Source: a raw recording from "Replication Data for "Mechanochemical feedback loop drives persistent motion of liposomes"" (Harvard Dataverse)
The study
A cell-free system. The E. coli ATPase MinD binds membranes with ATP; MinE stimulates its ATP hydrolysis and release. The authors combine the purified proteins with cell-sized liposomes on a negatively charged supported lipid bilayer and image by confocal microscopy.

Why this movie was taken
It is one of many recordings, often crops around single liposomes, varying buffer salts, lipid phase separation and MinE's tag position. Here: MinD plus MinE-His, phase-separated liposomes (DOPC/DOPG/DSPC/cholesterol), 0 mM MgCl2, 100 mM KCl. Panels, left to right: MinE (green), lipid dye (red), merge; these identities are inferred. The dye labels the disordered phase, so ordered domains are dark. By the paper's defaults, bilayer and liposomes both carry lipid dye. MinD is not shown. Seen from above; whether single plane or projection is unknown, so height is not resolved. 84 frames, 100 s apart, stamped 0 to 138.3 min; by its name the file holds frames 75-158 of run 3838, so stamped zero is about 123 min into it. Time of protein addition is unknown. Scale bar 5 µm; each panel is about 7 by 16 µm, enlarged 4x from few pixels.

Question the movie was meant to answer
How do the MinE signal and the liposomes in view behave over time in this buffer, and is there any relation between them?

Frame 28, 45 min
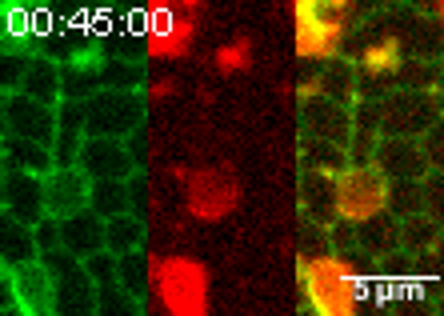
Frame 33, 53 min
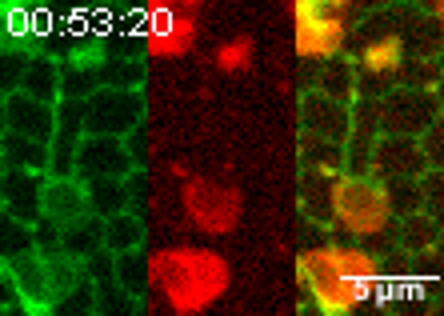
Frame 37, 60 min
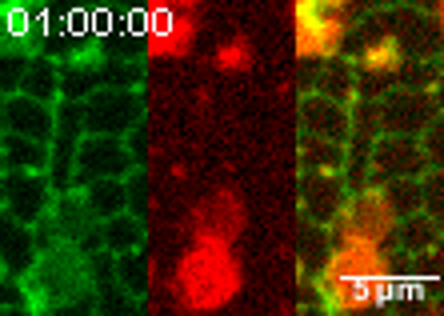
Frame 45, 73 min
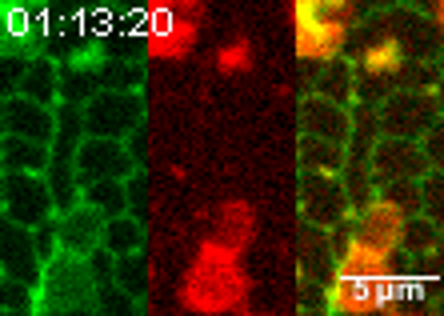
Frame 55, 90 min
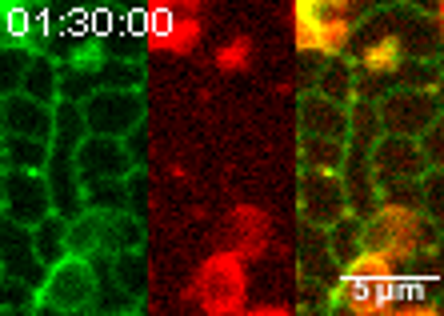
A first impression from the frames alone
The vesicle's path stays written in the MinE mesh as a long, narrow MinE-poor lane. Seen: the first strand follows the vesicle's trailing edge from about 30 min and a second joins by 43-45 min. The lane between them is roughly 1 µm wide and several µm long, although the vesicle is 2.6-3 µm across. It persists to 138 min, though subdivided, while most other compartments are rounder. A faint lipid line underlies the first strand. Inference: a quasi-stationary Min pattern stores the history of a moving membrane. The narrow width suggests that strands grow from points on the vesicle's rear rather than from the edges of its footprint. A MinE-coated membrane thread drawn from the vesicle could template the first strand. A wake that relaxed so slowly would mean the mesh has many long-lived states and no single preferred compartment shape.

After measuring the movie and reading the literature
Moving vesicle leaves a lasting protein wake
In one recording, a small lipid vesicle creeping across a net-like pattern of the bacterial protein MinE replaced the net under it with two long protein strands enclosing a narrow lane, which stayed open for about an hour and was then cut in two.

What is untested comes first. Nothing here perturbs the vesicle, so that it causes the lane is inferred from order in time. The two-strand lane was seen in 1 of 6 movies, for one vesicle. A simpler form, one strand following a vesicle's path, was seen in 3 of 6, from two of three runs.

MinD and MinE form a slowly changing net on the supported bilayer while liposomes creep over it. The dim vesicle, about 3 µm across, travels roughly 7 µm. At 7 of 7 heights the gap between the net's walls was smaller after it passed, falling from 1.85-2.8 to 1.2-1.5 µm, while an uncovered neighbouring wall held its place. The left wall moved at all seven heights, the right at six; near the old left wall a remnant stays at two. The new walls grow from bright spots on the vesicle's rear, the second as a stub at 30-35 min. The net is mostly rewritten, not uncovered. Drift and frame faults are too small to matter. The view is a rendered crop with unknown depth, so a raised membrane tube could pass for a wall.

The lane is about 5 µm long and one ordinary compartment wide. Its narrowness needs no special cause; its length along the track is what is unusual. It widens from 1.35 to 1.6 µm and, after about an hour, is cut by a crosswall. The record is slow to relax, but does relax.

In crop 3838-3 of the same run a larger vesicle pays out a strand along its track. The strand's ridge holds within 0.2 µm for about 108 min at 6 of 9 columns; at three the detector jumped to another ridge. Compartments reach 7.3 µm on visited and 4.1 µm on unvisited ground, but only 1 of 6 single-frame tests is below 0.05. In 3739-3 a strand also follows the path, yet visited compartments are not more elongated (1.34 against 1.45). 3838-2 shows no lane, and two movies with nearly stationary vesicles test little.

A lipid thread lies along the strand in 3838-3, and lipid with MinD in 3739-3, with clipping and point-selection caveats. In the target movie lipid under the strands is not clearly above ordinary walls.

Slow Min nets with several coexisting patterns are known, nearest in PMC6803595. What remains new is local rewriting by a moving vesicle. The source paper could not be read, only its record. Dragging a liposome over an established net, with and without a tether, would decide.

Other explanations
1. Strands pre-existed and were uncovered: largely rejected (<5%). Left wall shifted at 7 of 7 heights, right at 6 of 7. Caveat: a wall near the old left position remains at 2 heights, and the right wall at y=120 did not move.
2. Ordinary mesh regrowth without memory, the lane being a chance long compartment: about 20%. For: two-strand lane in only 1 of 6 movies; lane is one mesh spacing wide; compartments of aspect ratio 1.8 and 4.2 µm at frames 7-21 on ground not visited within this movie; in 3739-3 visited compartments are not more elongated (1.34 against 1.45 unvisited), although the longest is (6.3 against 4.8 µm). Against: aspect ratio 3.5-3.7, alignment with the track, edges stemming from the vesicle's rear.
3. Membrane tubes on or above the bilayer decorated with MinE, the mesh itself not rewritten: about 12% as the whole account. One strand each in two sister movies carries lipid; the second strand here has no clean lipid measurement. Height is not resolved in the target.
4. Artefact of imaging or rendering: about 3%. The movie is a plane or projection of unknown depth, so a raised tube would look like a wall, and the optical outline may exceed the true contact area. It is an authors' crop, 4x enlarged from about 0.2 µm pixels: the 1 µm left shift is 5 native pixels, the right shift only 1-3. Display scaling and bleed-through could make the lipid line but not new green walls in sequence.

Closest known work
Nearest opened: PMC6803595, review describing Glock et al. 2019: MinDE forms quasi-stationary meshes, spots and labyrinths that change slowly, with protein exchange and multistability. Same: slow persistent mesh. Left as new: a moving vesicle locally rewriting it and leaving a lane.
PMC6922632 (opened passages): minimal MinE peptides; quasi-stationary patterns whose outcome depends heavily on starting conditions. Same: history dependence. Differs: no vesicle.
PMC8155659 (opened passages): MinD with MinE-His gives stationary labyrinths and spots that coexist or switch. Differs: no liposomes.
PMC7986748 (opened passages): MinDE deforms flat vesicles on supported bilayers into tubules. Same: Min-driven tubules on a bilayer. Differs: no trail or mesh memory.
PMC8832490 (abstract only): actomyosin pulls lipid nanotubes from vesicles; analogous tether, other proteins.
Glock et al. 2019 itself was not opened.

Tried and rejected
Pre-existing strands: largely rejected. Drift or splicing: rejected. Lipid thread under the first strand here: two background schemes disagree and neither clearly exceeds ordinary walls. Narrowness as special: rejected, width equals mesh spacing. Elongation of visited compartments as a rule: pooled 3838-3 yes, single frames 1 of 6, 3739-3 no in the median; 3838-2 1.56 against 1.49 (n=7 and 4) and 3841-3 1.86 against 1.29 (n=6 and 117) are too few visited; main movie only 3 never-visited comp-frames. 'No single preferred compartment shape': not supported, as the lane keeps normal width and is cut. Not run, because the call limit was reached: whether crops 3838-3 and 3838-7 overlap, compartment orientation against track direction, and the thread ratio on unclipped pixels only.

